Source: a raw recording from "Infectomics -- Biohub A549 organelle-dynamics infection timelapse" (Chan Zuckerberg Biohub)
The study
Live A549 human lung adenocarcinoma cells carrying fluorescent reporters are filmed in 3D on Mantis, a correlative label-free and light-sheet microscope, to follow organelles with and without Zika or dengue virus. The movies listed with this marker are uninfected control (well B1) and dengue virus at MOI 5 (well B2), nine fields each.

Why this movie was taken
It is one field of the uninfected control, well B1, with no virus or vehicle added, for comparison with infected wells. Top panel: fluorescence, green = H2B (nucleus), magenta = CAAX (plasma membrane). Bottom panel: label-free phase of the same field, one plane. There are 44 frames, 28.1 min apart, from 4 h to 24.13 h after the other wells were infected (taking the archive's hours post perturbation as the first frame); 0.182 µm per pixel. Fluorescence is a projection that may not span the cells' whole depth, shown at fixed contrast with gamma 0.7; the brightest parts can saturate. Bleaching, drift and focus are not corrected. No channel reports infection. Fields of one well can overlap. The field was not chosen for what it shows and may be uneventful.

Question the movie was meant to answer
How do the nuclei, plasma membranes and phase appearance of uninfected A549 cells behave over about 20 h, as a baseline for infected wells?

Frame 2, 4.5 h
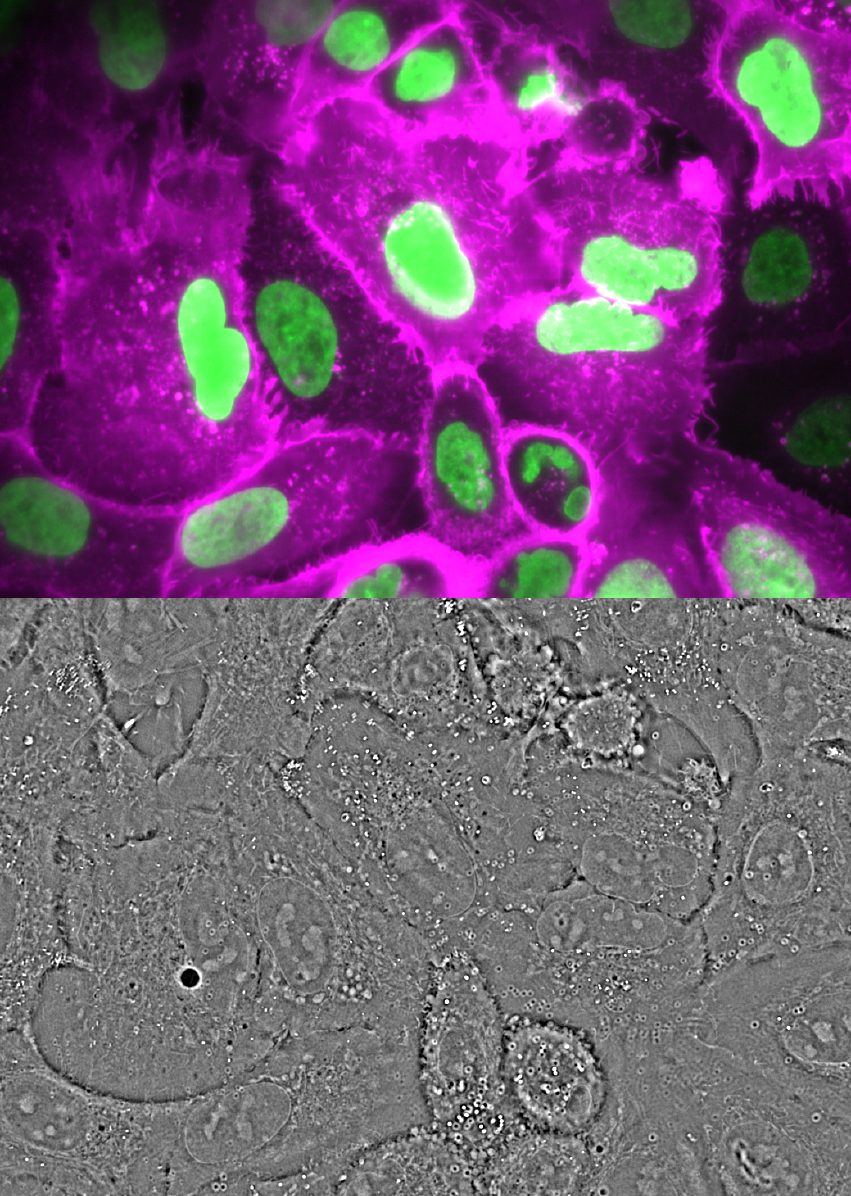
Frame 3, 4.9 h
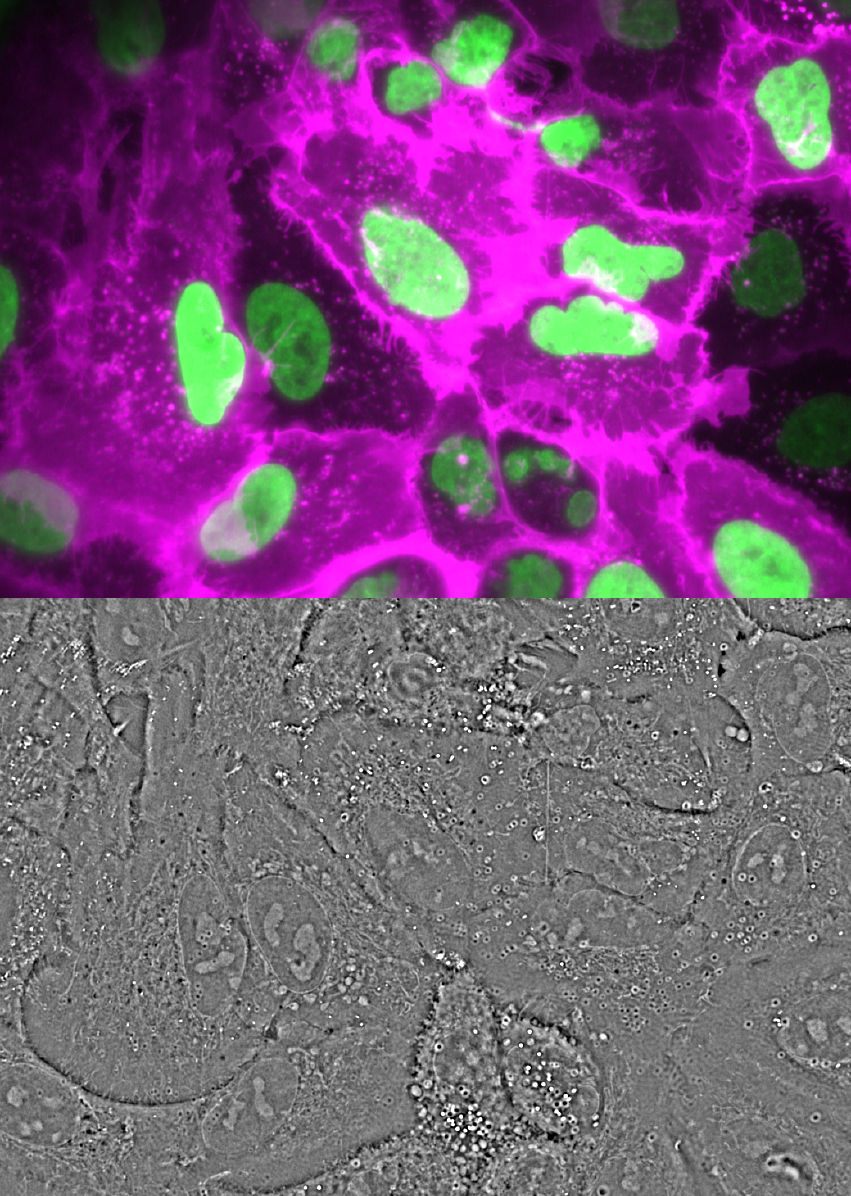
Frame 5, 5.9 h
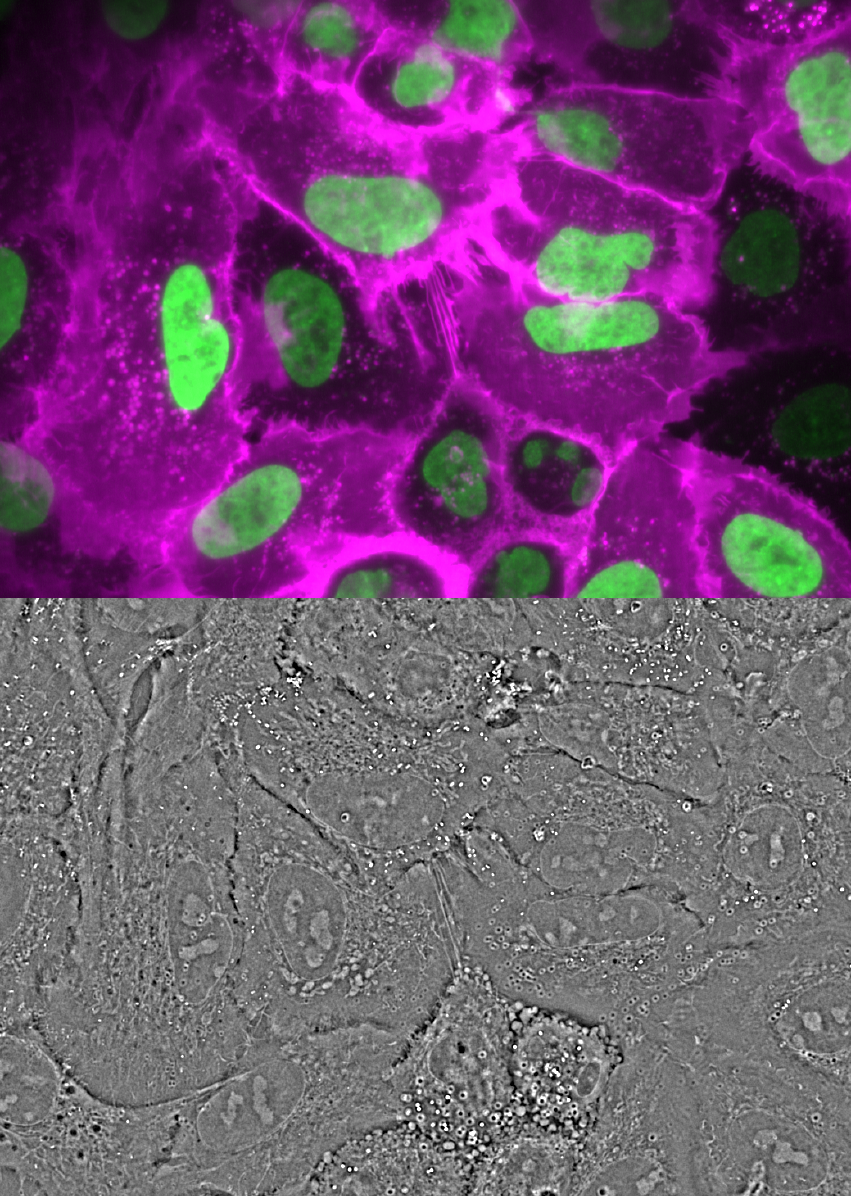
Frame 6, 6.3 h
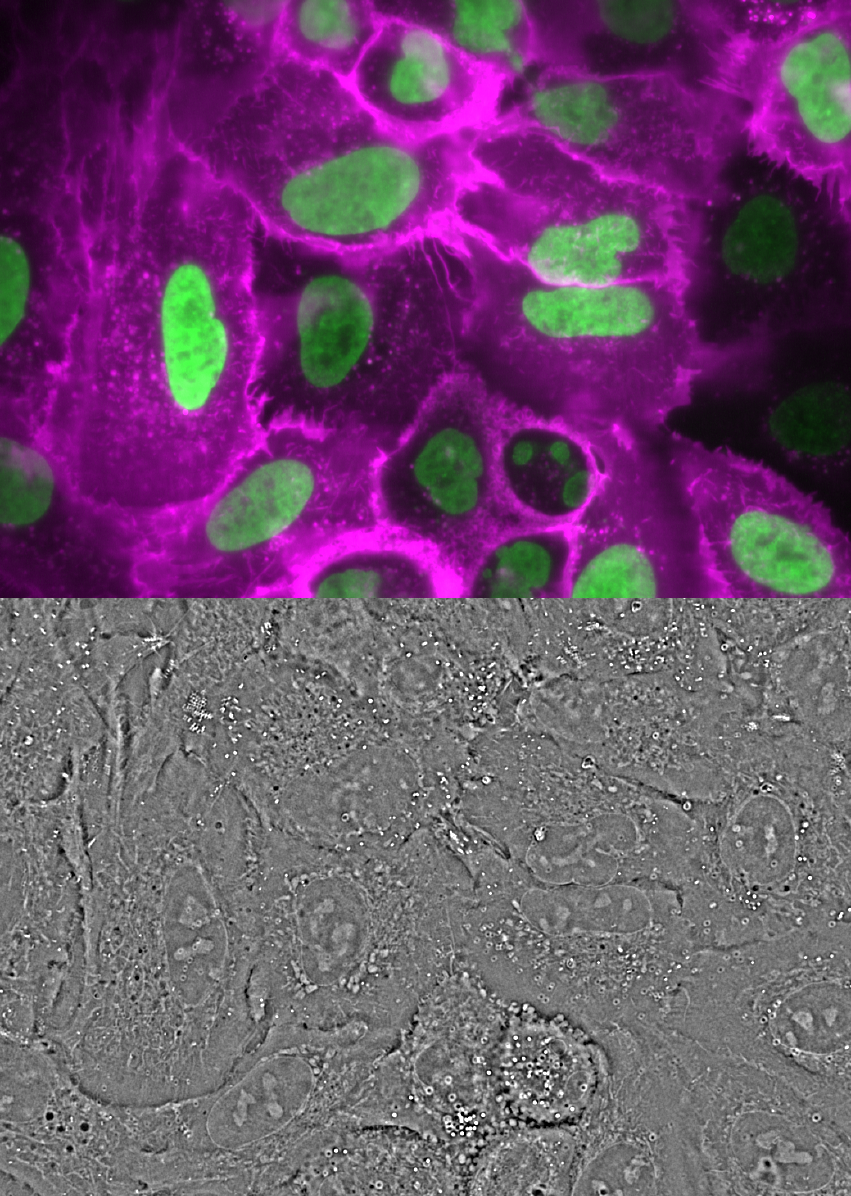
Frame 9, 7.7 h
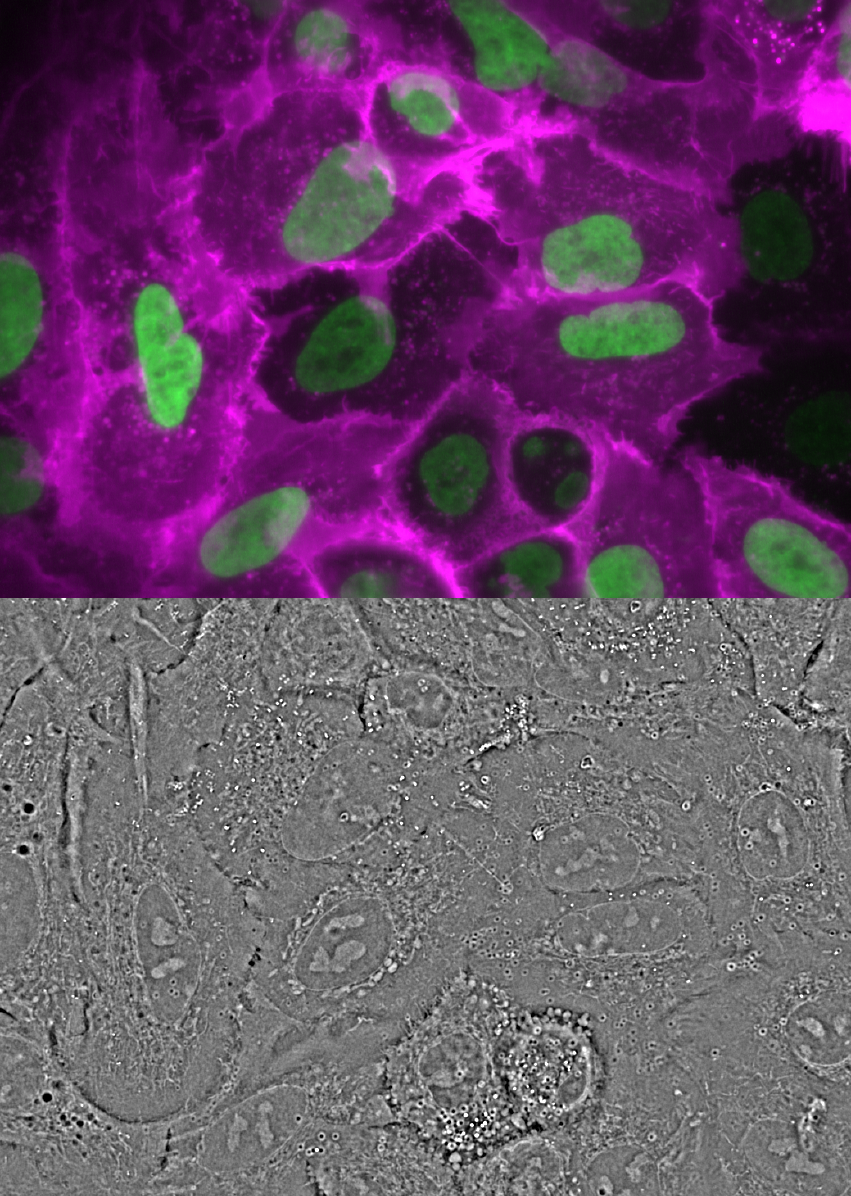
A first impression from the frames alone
Sister nuclei joined by an H2B bridge separate, begin to decondense, then come back together. Seen: two nuclei joined by an H2B-positive thread with a dense bead at 4.9-5.9 h, tapered nuclear ends at the bridge, shortening by 7.3 h and contact by 7.7 h, without a CAAX boundary afterwards. Established: unresolved chromatin bridges can cause cytokinesis failure. Inference: furrow regression let the two halves rejoin. The moving bead and the fast approach could mean elastic recoil of stretched chromatin, or simply cytoplasmic pulling after regression. Spontaneous failure in an uninfected control is important before attributing binucleation to virus.

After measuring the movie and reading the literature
DNA-tethered sister nuclei reunite after failed division
In an uninfected cancer-cell culture, one cell (a single event) began to divide while a strand of DNA still tied its two new nuclei together; within about three hours the two halves appear to have merged again, and the nuclei then stayed pressed together for at least 16 hours.

This rests on one division (n = 1), and the decisive tests, a z-stack, midbody markers, a test of shared cytoplasm and cutting the bridge, could not be run.

An uninfected A549 cell is mitotic in the first frame and is two rounded, blebbing halves by the second. From 4.9 h the new nuclei are tied by an H2B-positive thread with a thicker segment, and both are drawn out where it attaches. The first reader's observation is right.

The nuclear gap was 12.6, 14.6 and 12.5 µm at 4.9-5.9 h, then 9.1, 3.5 and 0.2 µm by 7.3 h; a measure along the thread gives the same order. A dark gap in the membrane channel lay between the daughters until 6.3 h and had closed by 6.8 h; from 7.3 h no membrane line was seen between the nuclei. The same channel shows boundaries between other sisters, including a very dim pair. The nuclei stayed paired to 24.1 h, and phase shows a line between them to 20.9 h, so they look pressed together and not fused.

Furrow regression is the best reading, about 85%. Projection could hide a thin membrane or make nuclei appear to overlap; it did miss one daughter's chromatin in frame 2. It would not readily make a thread lasting five frames or a single-plane contact line. That the bridge caused the failure is established elsewhere and untested here. The force on the nuclei is open: they did not approach for about an hour, then closed at about 0.15 µm/min, and the thread was bent when longest. This is unlike free recoil, though tension may contribute. The brightness ratio of the nuclei varied from 1.09 to 0.32 and back, so brightness supports no claim.

Of ten control divisions inspected closely, two failed: this one and an asymmetric one in another field. Eight stayed divided while followed, some only briefly. One dengue division stayed divided. The exact sequence recurred in none of five other movies. Spontaneous failure therefore occurs in this control well, but these hand-picked divisions give no rate and no comparison with virus.

No paper comes with the record. The nearest I opened, PMC3343085, filmed bridge-induced furrow regression and binucleation in three mammary cells, 4.6-12 h after anaphase. What is left is an earlier, spontaneous A549 example with the reunion measured: a known kind of event.

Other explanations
Rivals 1-3 are alternatives to the best explanation and share the other 15%; 4-6 are compatible with it.
1. Both cells divided fully and one nucleus merely overlaps the other in projection, or a thin membrane is missed. For: projection may not span full depth; chromatin missed in frame 2. Against: single CAAX outline, phase contact line with no cytoplasm between, stable pairing to 24 h. About 9%.
2. The sisters completed cytokinesis and fused later. Against: no break in the thread seen, gap closed within about 3 h; 28-min sampling could miss a brief separation. About 4%.
3. The contacting nuclei belong to different cells. Against: the thread links the same two nuclei frame to frame. About 2%.
4. Elastic recoil as the main driver of the approach. For: tapered ends, shortening thread, published tension on bridged nuclei. Against: about 1 h without approach, then about 0.15 µm/min, thread bent when longest. About 15%.
5. Nuclear fusion into one bilobed nucleus. Against: phase line to 20.9 h in one plane; a small channel cannot be excluded. About 10%.
6. Phototoxicity contributed: strong bleaching. Mitosis was already under way at frame 1; cannot tell.

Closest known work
Nearest: PMC3343085 (opened, passages). H2B-GFP live imaging of human mammary epithelial cells with telomere dysfunction; persistent chromatin bridges induced furrow regression and binucleate cells (n = 3), 4.6-12.0 h after anaphase onset; nuclear strings could persist 21.3 h. Same: bridge, furrow ingression, regression, binucleation. Differs: cell type, cause of the bridge, timing (here about 2.3-3.3 h, anaphase being between frames 1 and 2). Left as new: only a spontaneous, untreated A549 example with the approach measured and the nuclei staying apposed for 16 h; the passages I read do not describe this, but I did not read the whole paper or see its video.
PMC5192180 (opened, passages): DLD1 cells with Aurora B S227A expression or PKC-epsilon inhibition show bridges and binucleate outcomes; induced.
PMC12528419 (opened, passages): bridged nuclei are distorted and under tension; suggests tension falls after bridge resolution or furrow regression.
PMC8699595, PMC11090133 (title/abstract only): abscission checkpoint review; late cytokinetic regression making binucleate human hepatocytes.

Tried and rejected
Histone exchange between paired nuclei: brightness ratio 1.09 to 0.32 to about 0.9, but the fall precedes contact, so depth or shape is likelier. Nuclear area as a decondensation measure: nucleus 1 is cut by the image edge and the threshold varies. First segmentation failed from frame 9, so later contact rests on profiles and the eye. Nuclear fusion: not favoured because of the phase line. Infection effect: too few dengue divisions to compare. Projection artefact: could produce apparent nuclear overlap and could hide a thin membrane or the frame-2 chromatin, but would not readily produce the thread over five frames or the coincident closure of the gap in CAAX and the single-plane phase contact line.

